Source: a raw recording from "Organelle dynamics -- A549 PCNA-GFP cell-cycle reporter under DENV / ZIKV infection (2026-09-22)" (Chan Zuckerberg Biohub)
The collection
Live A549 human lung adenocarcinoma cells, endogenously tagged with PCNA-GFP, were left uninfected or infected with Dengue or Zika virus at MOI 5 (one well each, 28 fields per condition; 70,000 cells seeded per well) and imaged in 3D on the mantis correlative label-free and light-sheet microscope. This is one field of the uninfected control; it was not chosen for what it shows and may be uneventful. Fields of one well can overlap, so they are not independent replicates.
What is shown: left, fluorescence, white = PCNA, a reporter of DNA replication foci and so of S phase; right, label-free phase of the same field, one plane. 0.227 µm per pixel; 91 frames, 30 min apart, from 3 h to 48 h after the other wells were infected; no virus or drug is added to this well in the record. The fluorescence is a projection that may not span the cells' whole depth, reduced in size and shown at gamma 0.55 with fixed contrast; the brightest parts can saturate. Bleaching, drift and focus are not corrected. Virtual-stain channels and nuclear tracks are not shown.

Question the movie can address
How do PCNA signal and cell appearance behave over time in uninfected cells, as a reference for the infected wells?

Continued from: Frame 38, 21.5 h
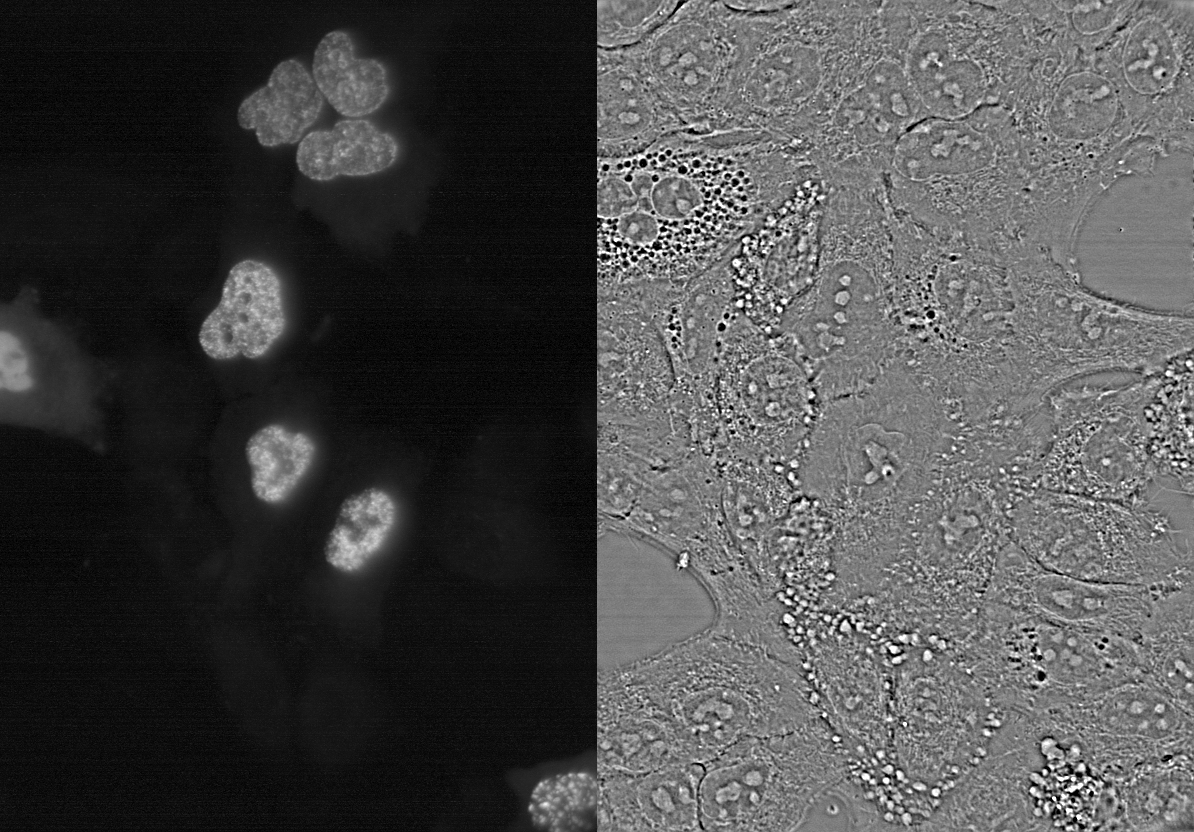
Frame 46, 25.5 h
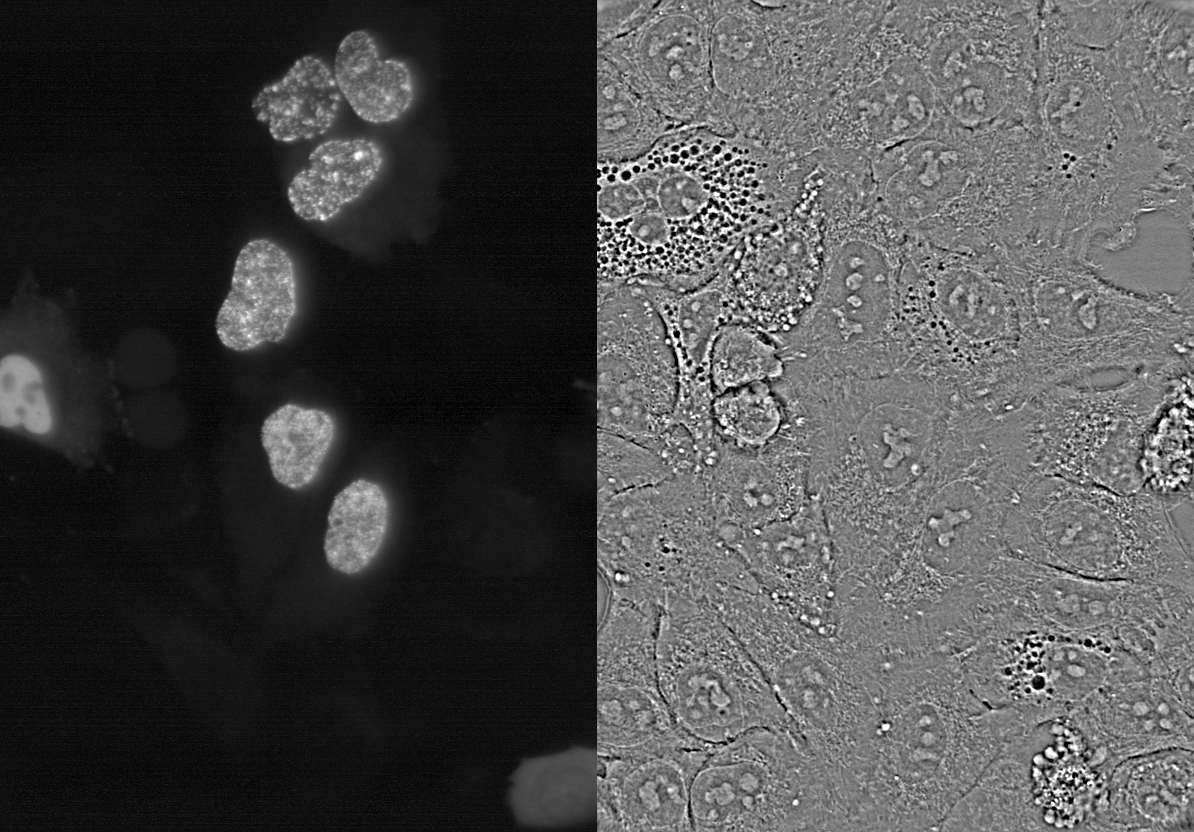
The oldest daughters are reaching late S. In the left and lower nuclei of the trio, fine foci condense into separate bright clusters by 25.0–25.5 h, probably at late-replicating heterochromatin. That is some 14–15.5 h after foci appeared; earlier cells were already in S when first seen, so theirs cannot be compared. The later-starting daughter now has scattered brighter foci and a bright rim, consistent with mid S, while the newest pair keeps dense fine foci in enlarging, rounder nuclei.

The lower-right corner cell unloads its clamps abruptly: coarse clusters at 22.0 h give way to a smooth nucleus by 22.5 h. By 23.5 h PCNA is even and diluted through the cell, so its G2 lasted only about 1 h. It is rounded at 24.0 h, and by 25.5 h a faint nucleus has re-formed amid bright cytoplasm, so mitosis is over, though the field edge hides whether it split. The left-edge cell stays focus-free in G1 at least 8 h after mitosis.

A vesicle-rich central cell, still flat at 24.0 h, rounds by 25.0 h and divides by 25.5 h. A right-edge cell stays round from about 22.5 to 25.0 h, then blebs; division and death remain possible. Spreading cells have nearly closed the left gap.

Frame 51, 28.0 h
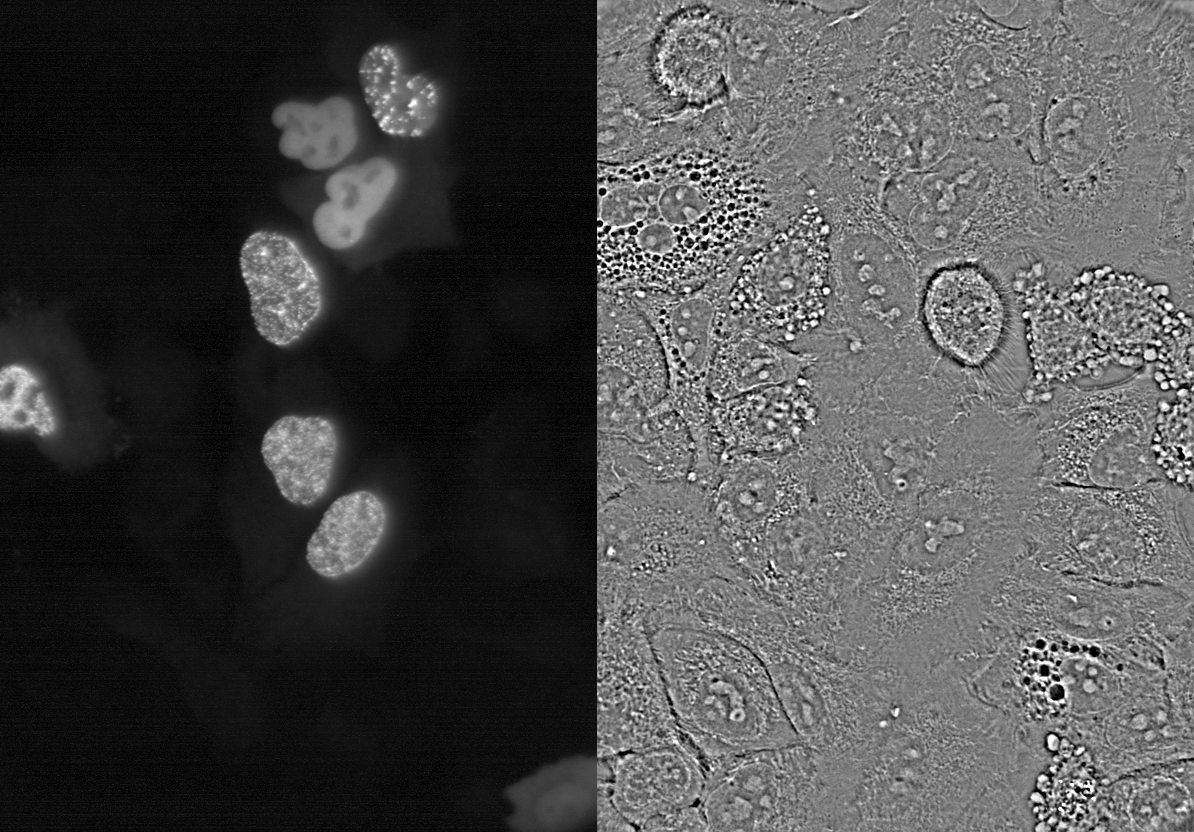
Two of the oldest daughters finish replicating. The left nucleus of the trio keeps late-S clusters at 26.0 h, has only specks at 26.5 h and is smooth by 27.0 h; the lower one still has clusters at 27.0 h and is smooth by 27.5 h. Clamp unloading therefore takes about an hour or less, ending S phases of roughly 16 h and 17.5 h. Both remain flat, consistent with early G2. Their neighbour reaches the coarse late-S pattern by 28.0 h.

The left-edge cell loads clamps between 26.0 and 26.5 h, after a G1 of about 9–10 h. Slow PCNA reimport thus did not prevent S entry. The lower-right cell, by contrast, still holds much PCNA in its cytoplasm and only a faint nucleus some 3 h after mitosis. The later-starting daughter brightens at its rim, consistent with mid S, while the newest pair keeps fine foci.

PCNA-negative cells keep dividing. The right-edge cell is two blebbing bodies from 26.0 h, so its long rounding of about 2.5–3 h ended in division rather than death. One near the right gap is pinching and blebbing at 27.5 h and respreading by 28.0 h, while two others round up. Such rounded cells show faint fluorescence, probably autofluorescence or weak tag concentrated by rounding.

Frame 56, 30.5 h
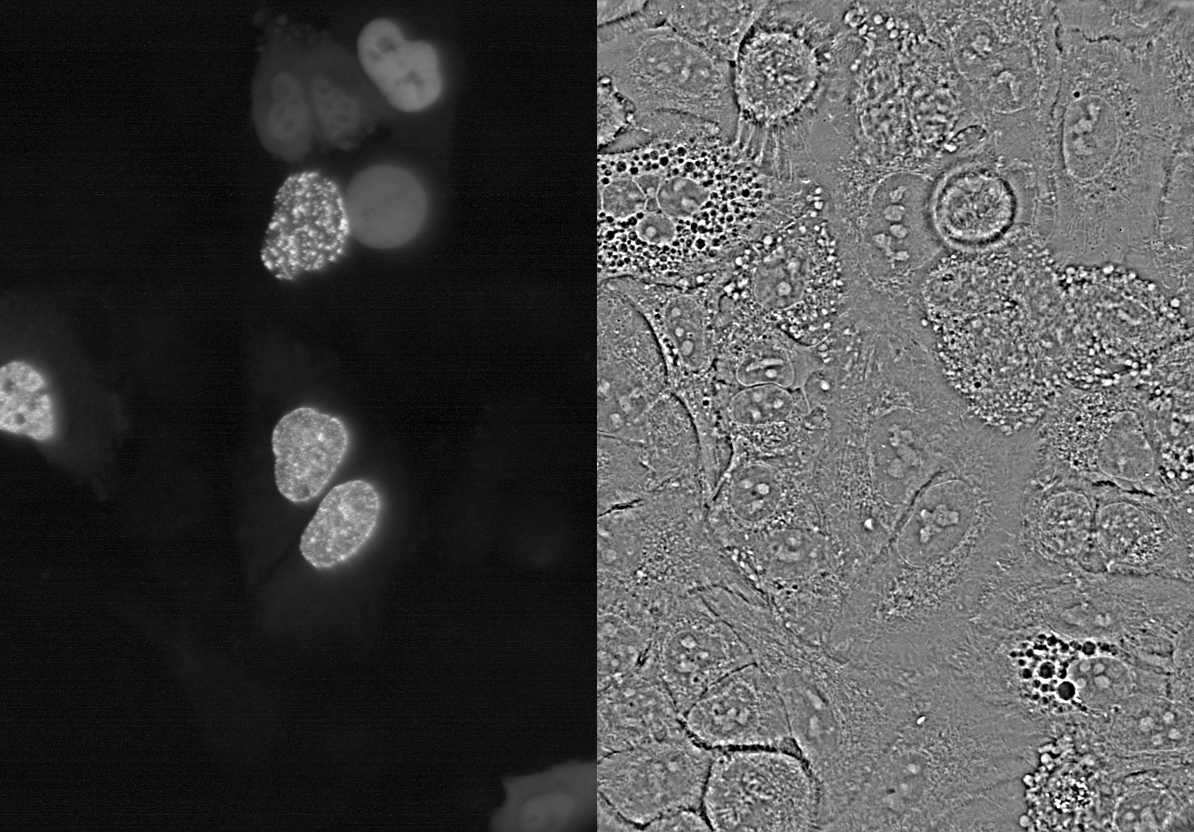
Tagged cells followed from birth now complete a full cycle. The trio's left cell leaks PCNA from its fading nucleus as it retracts at 29.0 h, appears as two blebbing daughters by 29.5 h, and respreads with weak nuclear reimport by 30.5 h. Its G2 lasted about 2 h. As the younger sister that migrated into the trio, it divided about 24 h after its own birth. The lower cell still has a distinct nucleus at 30.0 h, but by 30.5 h it has rounded and PCNA fills it evenly, so its envelope has broken down after a G2 of about 2.5–3 h. The third cell unloads its late-S clamps by 28.5 h and remains in G2.

The later-starting daughter's fine foci separate into bright clusters from 29.5 h, marking late S about 14 h after entry. The newest pair and left-edge cell keep dense foci.

PCNA-negative cells also divide: one beside the right gap splits by 28.5 h, and another shows a probable metaphase plate at 29.0 h before splitting by 29.5 h.

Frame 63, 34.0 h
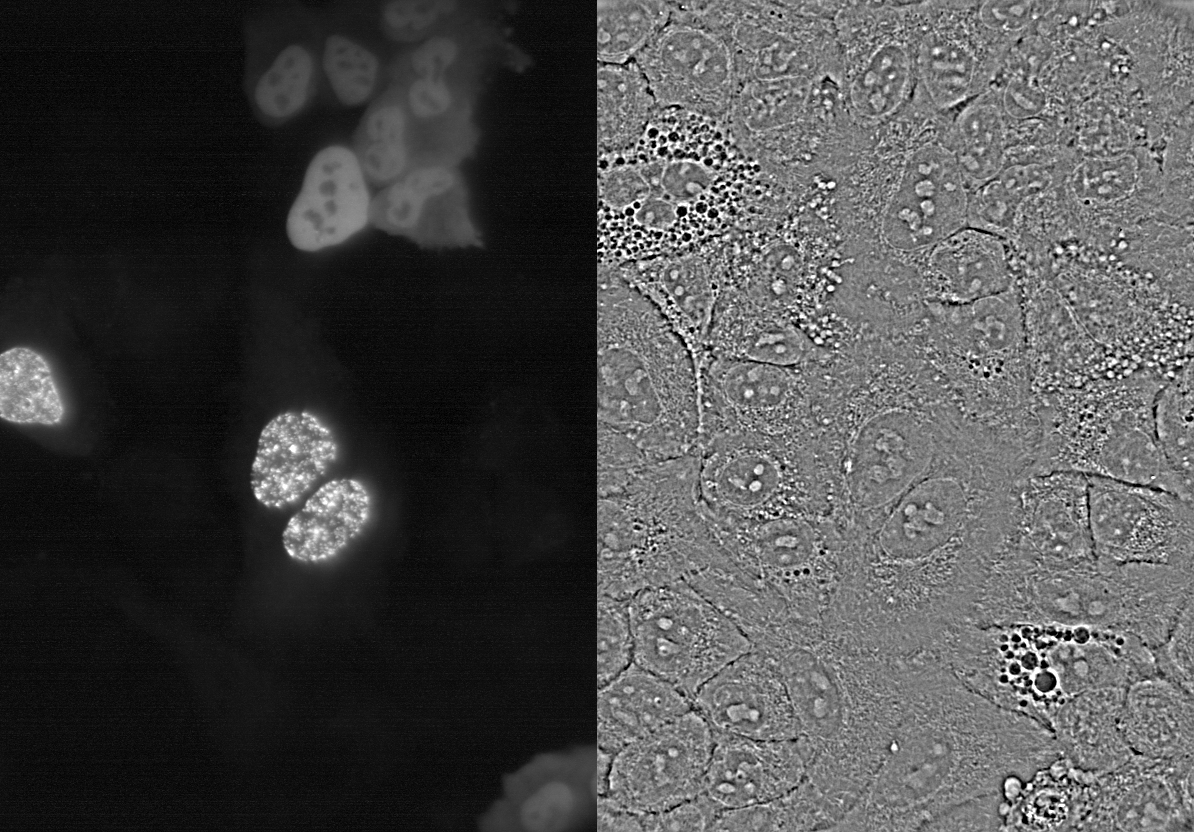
The trio's two remaining members complete their cycles, so all three have now divided. The lower cell splits into blebbing daughters by 31.0 h. The third still holds nuclear PCNA then but has become two dim, respreading bodies by 31.5 h, after a G2 of about 2.5 h. By 34.0 h their four daughters and the earlier pair form a dim cluster of lobed, focus-free nuclei in G1; several still have substantial cytoplasmic PCNA, so import is incomplete.

The later-starting daughter's late-S clusters thin by 31.5 h, leave only specks at 32.0 h, and are gone by 33.5 h. Its S phase lasted about 16–17 h, and its large, smooth nucleus is now in G2.

The newest pair moves together from fine, rim-edged foci to coarse clusters from 33.0 h, reaching late S about 13 h after entry. The left-edge nucleus remains in S.

PCNA-negative cells divide too: one beside the lipid-droplet-like vesicles shows a probable metaphase plate at 33.0 h and splits by 33.5 h.

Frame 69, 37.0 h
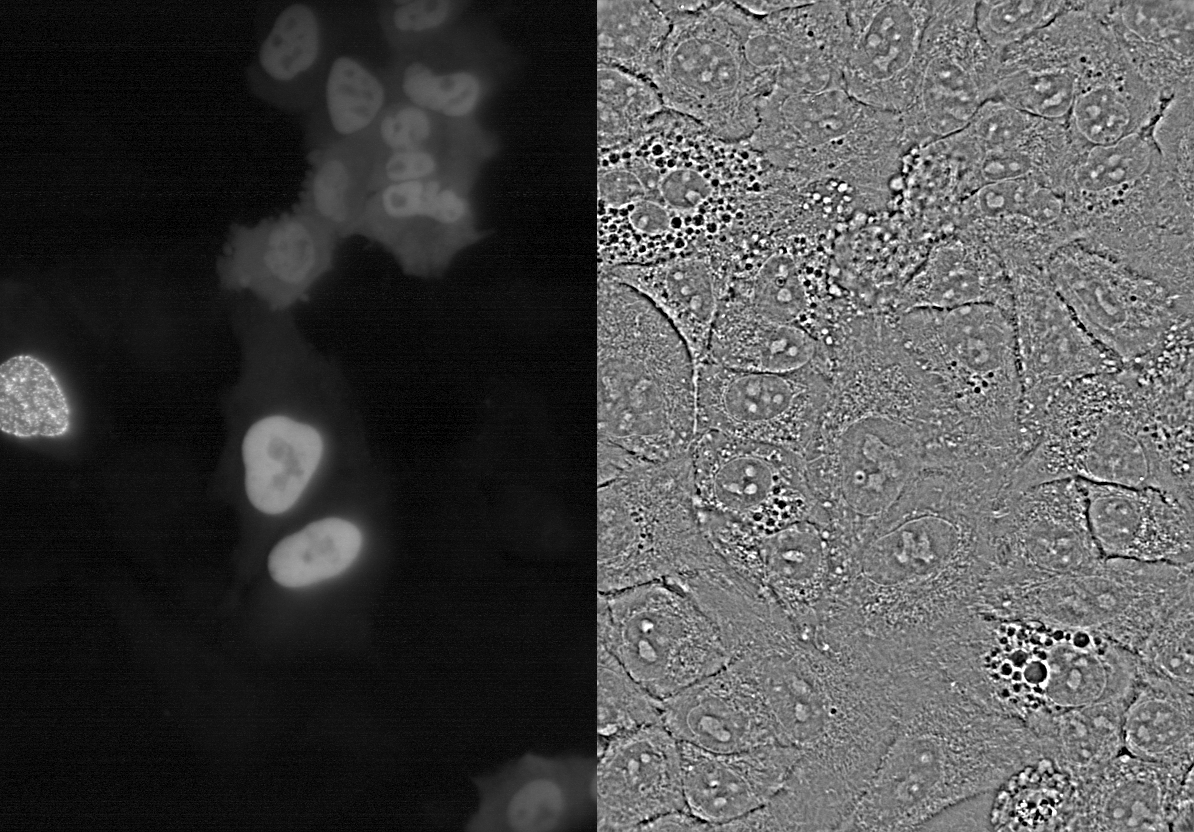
The newest sister pair finishes replicating almost together. The lower nucleus carries coarse late-S clusters at 34.5 h and is smooth by 35.0 h. The upper one drops from bright clusters at 35.0 h to a few specks at 35.5 h, then none by 36.0 h. Clamp release is therefore abrupt after an S phase of roughly 15–16.5 h, and sisters that entered S nearly in step also left it within about an hour of each other. Both are now in G2, far brighter than the newborn G1 nuclei, probably because PCNA accumulated over the cycle and was then halved at division.

The later-starting daughter is intact at 35.5 h, rounded with envelope broken down by 36.0 h, split by 36.5 h, and respreading with weak reimport by 37.0 h. Its cycle took about 31 h, against 24–27 h in the trio, mainly because of its long G1.

The left-edge nucleus gains a bright rim, consistent with mid S. The dim cluster remains focus-free in G1.

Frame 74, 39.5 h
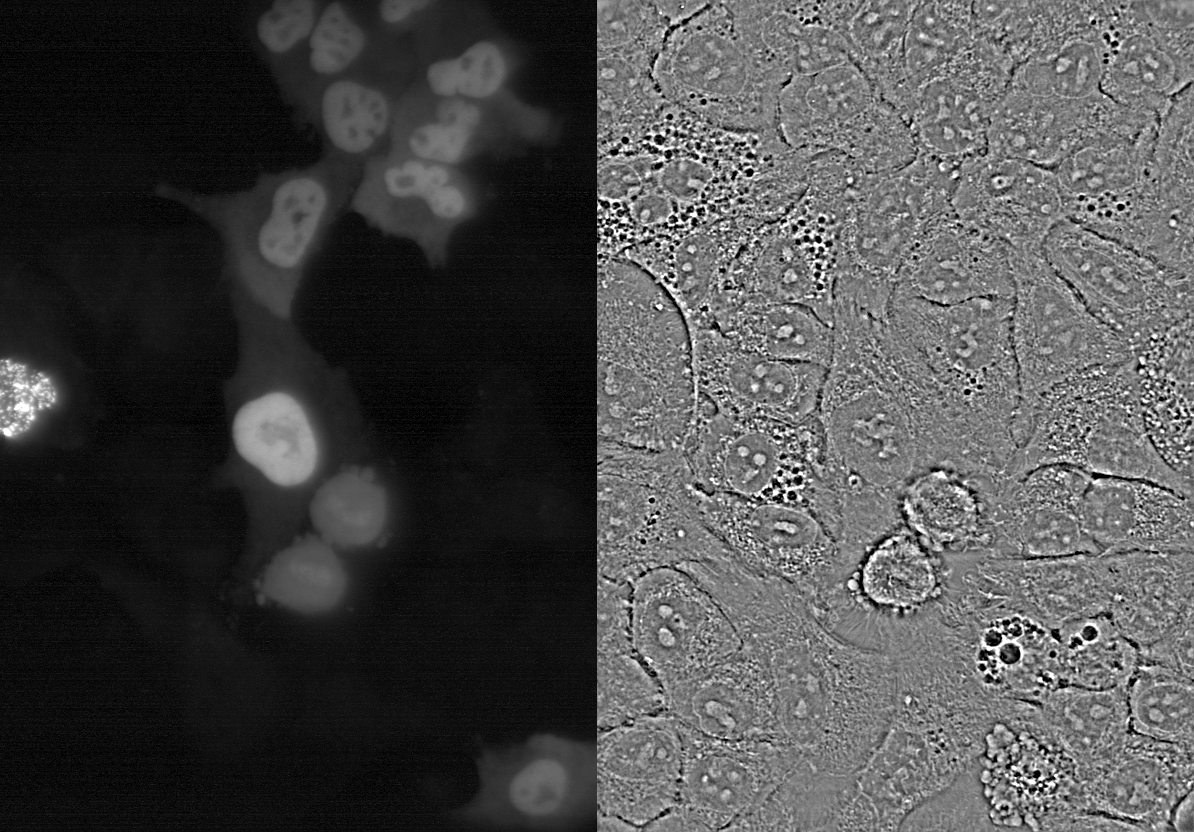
The sister pair that stayed in step through S phase separates in G2. The lower cell's nucleus is intact at 38.5 h, but by 39.0 h the cell has rounded and PCNA fills it evenly after envelope breakdown; two blebbing daughters are present by 39.5 h. Its G2 lasted about 3.5–4 h, much like the later-starting daughter's and well above the 1–3 h of earlier cells, and its cycle about 26 h. The upper sister remains flat in G2 at least 3.5 h after losing its foci.

The left-edge nucleus gathers PCNA into coarse, bright clusters, clearest at 39.5 h, reaching late S about 13 h after entry. The newest daughters at the cluster respread and restore nuclear PCNA. The trio's daughters remain focus-free after 8–10 h, a G1 longer than most timed earlier. The lower-right corner cell is still focus-free some 14 h after its mitosis, with slowly rising nuclear PCNA, so its G1 is already the longest here.

Untagged cells also divide: one at the right rounds at 38.0 h and splits by 38.5 h. The droplet-laden cell below it rounds at 38.5 h and splits by 39.0 h, passing droplets unequally to both daughters. The blebbed cell at the lower right has not respread, so it is probably dying.

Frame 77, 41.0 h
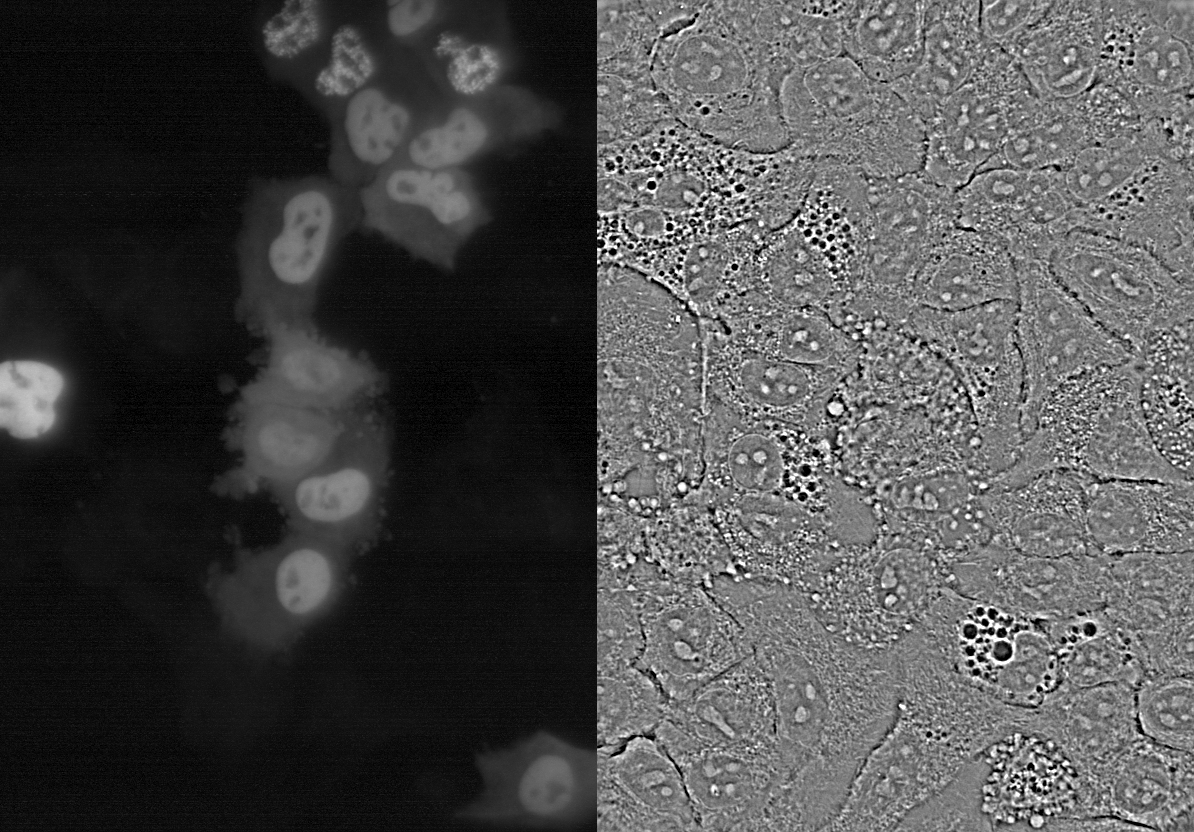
The upper sister completes G2 and divides, about 1.5 h after its partner. At 40.0 h its PCNA becomes streaky with a fluted nuclear edge, and the dark nucleoli have faded. That suggests prophase, with condensing chromosomes excluding the free clamp. By 40.5 h the envelope has broken down and PCNA fills a rounded cell; by 41.0 h two blebbing daughters are respreading with weak nuclear reimport. Its G2 lasted about 4.5 h and its cycle about 28 h, so these sisters diverged mainly in G2. The lower sister's daughters already have smooth G1 nuclei.

The left-edge nucleus keeps late-S clusters through 40.5 h but is smooth at 41.0 h. Its clamps therefore unloaded within half an hour, ending an S phase of about 14–15 h.

In the cluster, foci appear in one nucleus by 40.0 h and two more by 40.5 h. If these are the trio's daughters, their G1 lasted roughly 9–11 h. The others remain in G1.

An untagged cell at the left rounds at 40.5 h and is blebbing and respreading by 41.0 h, consistent with division.

